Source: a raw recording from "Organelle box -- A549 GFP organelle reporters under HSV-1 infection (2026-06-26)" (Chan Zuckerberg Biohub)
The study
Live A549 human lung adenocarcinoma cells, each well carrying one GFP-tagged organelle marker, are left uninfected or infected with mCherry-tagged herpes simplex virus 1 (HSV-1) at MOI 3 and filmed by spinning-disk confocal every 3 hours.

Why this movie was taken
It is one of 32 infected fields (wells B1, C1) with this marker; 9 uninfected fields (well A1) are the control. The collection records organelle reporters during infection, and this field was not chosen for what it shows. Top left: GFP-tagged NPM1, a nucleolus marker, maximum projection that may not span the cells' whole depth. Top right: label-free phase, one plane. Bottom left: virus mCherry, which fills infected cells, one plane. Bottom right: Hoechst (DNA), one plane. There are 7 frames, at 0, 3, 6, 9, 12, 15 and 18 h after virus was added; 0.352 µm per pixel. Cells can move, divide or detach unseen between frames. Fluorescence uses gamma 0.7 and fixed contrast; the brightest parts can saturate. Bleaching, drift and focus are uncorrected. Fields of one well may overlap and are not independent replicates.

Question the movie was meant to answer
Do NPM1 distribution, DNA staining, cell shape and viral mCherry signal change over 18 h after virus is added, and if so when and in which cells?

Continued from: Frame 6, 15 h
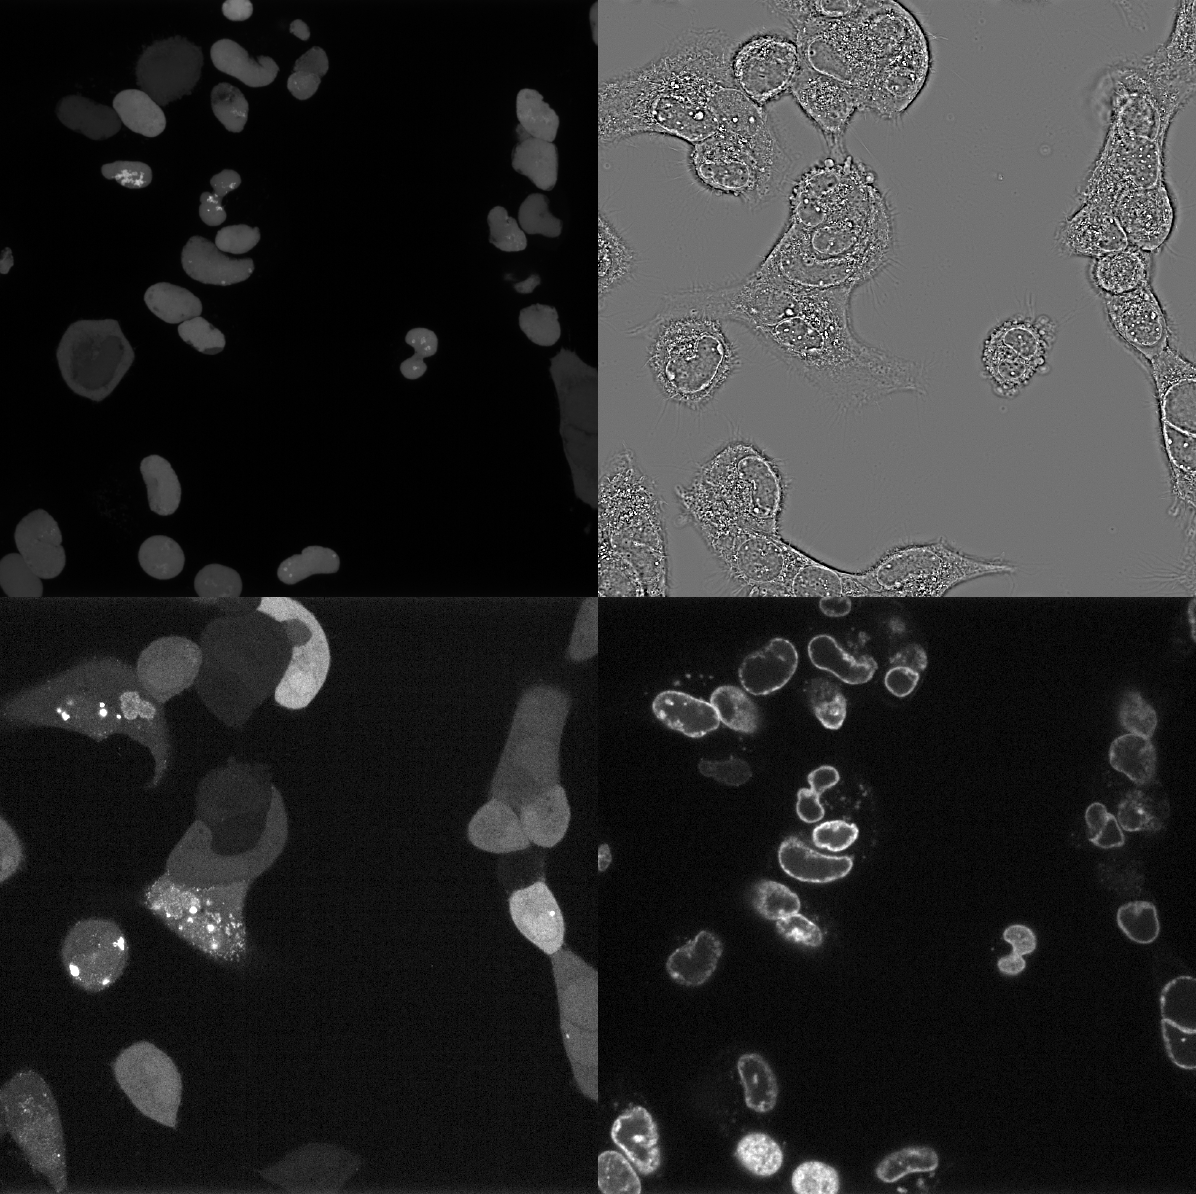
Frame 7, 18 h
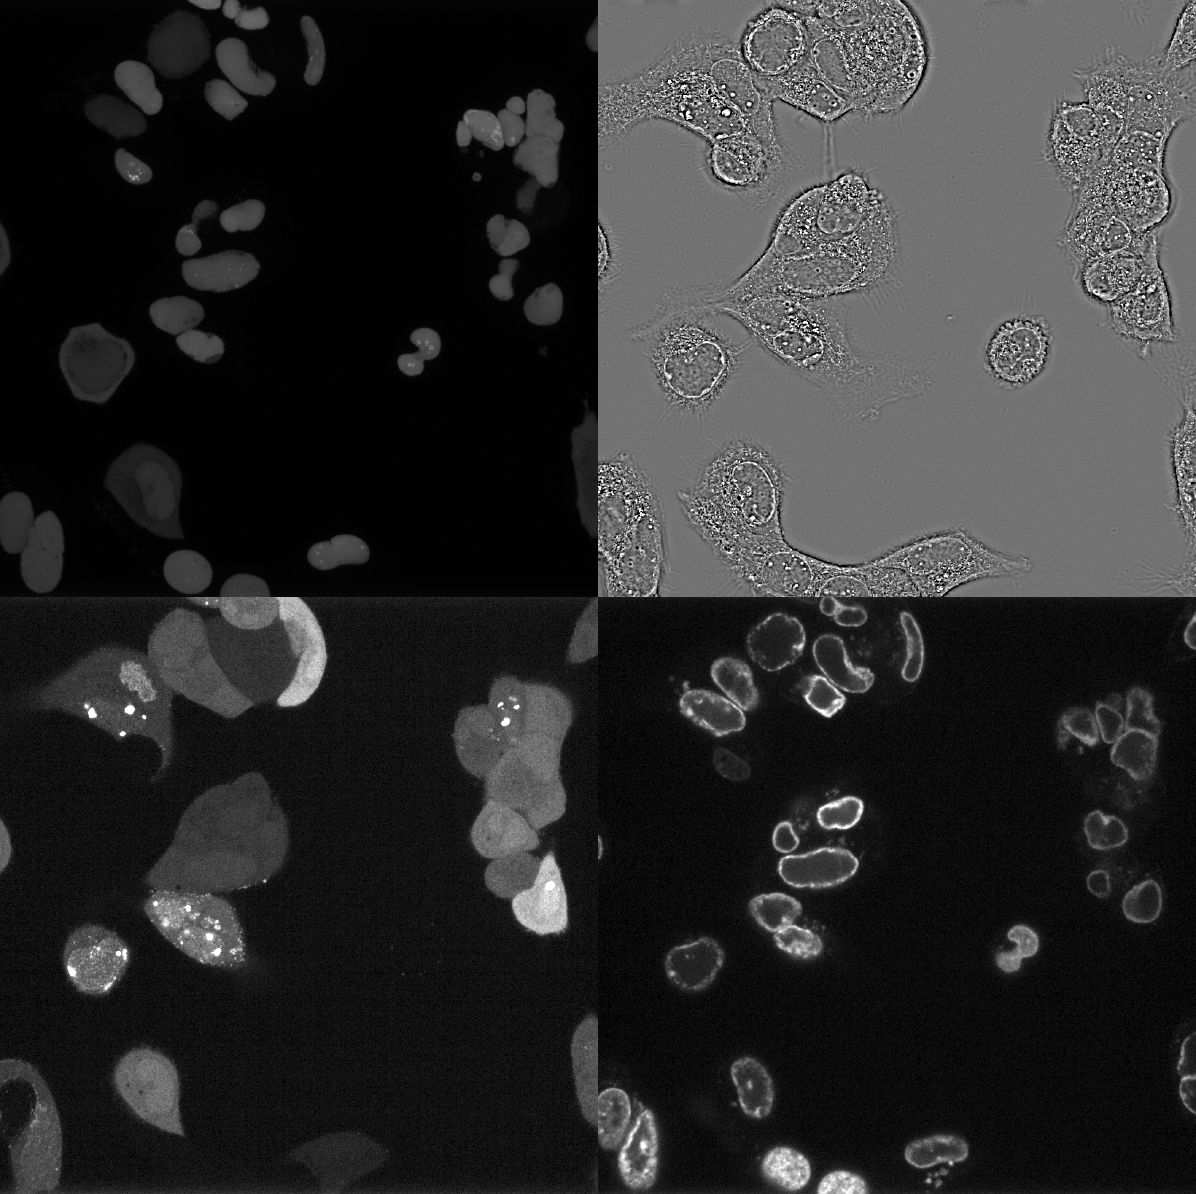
Infected cells in the central cluster have probably fused. At 15 h a sharp border separated a weakly mCherry-positive rounded cell from the roughly three times brighter crescent-shaped cell around it; now that border is gone and one body holds nearly even mCherry and several rimmed nuclei, as expected if their cytoplasms mixed. In other work, HSV-1 gB, gD and gH/gL suffice for cell-cell fusion (PMC10892784); overlap or a focus change in this single plane remains possible. The granular cell below keeps its own border, still lined with grains, so fusion is not general. In a fused body, mCherry around a nucleus does not prove that nucleus was infected directly.

Loss of NPM1 confinement has reached the teardrop-shaped infected cell low in the field: NPM1 fills its cytoplasm but remains about twice as strong in the nucleus, probably an intermediate stage of leakage.

The left nucleus that long kept compact nucleoli now has only a few small NPM1 foci, still without clear mCherry. The two dispersed lower nuclei remain rimless and mCherry-negative. In the round left cell, fine mCherry grains accompany the large foci again, so their coalescence was not a lasting, one-way process.

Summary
NPM1 condenses in nucleoli while ribosome production is active. HSV-1 takes over RNA polymerase II and fills the nucleus with replication compartments, so NPM1 and chromatin layout report how far infection has gone. At 0 h most nuclei held compact, lobed nucleoli, but a minority had only faint ones. By 3 h many nucleoli had thinned into beads, before any detectable mCherry, and some cells had contracted. Viral expression appeared at 6 h in two or three cells, reached about ten at 9 h and more than a dozen at 12 h. One chromatin rim was visible at 3 h; rims were widespread from 9 h, probably because replication compartments displaced chromatin. Neighbouring cells probably fused by 9 h at the upper left and between 15 and 18 h in the centre. At 15-18 h NPM1 entered the cytoplasm of some rimmed cells, suggesting a leaky nuclear envelope or altered transport. Cells rounded and retracted until 9 h, then some respread. A few cells never became clearly mCherry-positive.

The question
Yes at the level of the field, only partly cell by cell. mCherry rises from 6 h, first in the upper-left edge cell and the oval nucleus left of centre. Nucleolar NPM1 contrast falls from 3 h (median about 3.3 to 2.2, then 1.4 by 15-18 h), and cell-covered area drops from 79% to 46% by 9 h. Two other infected fields also lose NPM1 contrast, retract and gain chromatin rims. Two uninfected fields keep compact nucleoli (3.0-4.8), gain covered area and develop no comparable hollow chromatin, so Hoechst or imaging alone is an unlikely cause; only one uninfected well was available. Rims accompany mCherry closely and sometimes precede it, and NPM1 leakage appears in mCherry-positive cells. Single cells vary: the two lower nuclei lost their faint nucleoli yet stayed rimless and mCherry-negative, while an infected bilobed nucleus kept foci at 15 h. Three-hour gaps leave some identities uncertain.

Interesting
1. NPM1 loses nuclear confinement in only some infected cells. The round left cell goes from almost wholly nuclear to brighter in cytoplasm within 3 h, while the very bright mCherry cell at the right keeps NPM1 nuclear, so leakage does not simply follow viral expression. Redistribution: sure; envelope damage: a guess. Test with an inert nuclear reporter, lamin imaging and a nuclear-egress mutant.

2. mCherry is not only a cell fill. Some cells form grains, large foci, a lobed cluster over the nucleus or grains along a cell border, while others stay diffuse. This could separate replication sites, particle assembly and protein aggregates, or different infection stages. Pattern: sure; cause: open. Test with ICP8 and capsid staining and electron microscopy.

3. Fusion probably spreads the reporter, and then viral product, between cells. At the upper left, even mCherry surrounds two nuclei at 9 h but grains reach the second only at 12 h; the nuclei keep a roughly fourfold NPM1 difference to 18 h, so NPM1 scarcely exchanges between them. In the centre a sharp mCherry border vanishes between 15 and 18 h. Moderately sure, because overlap is possible. Test with z-stacks every few minutes, mixed cytoplasmic labels and a gB-deficient virus.

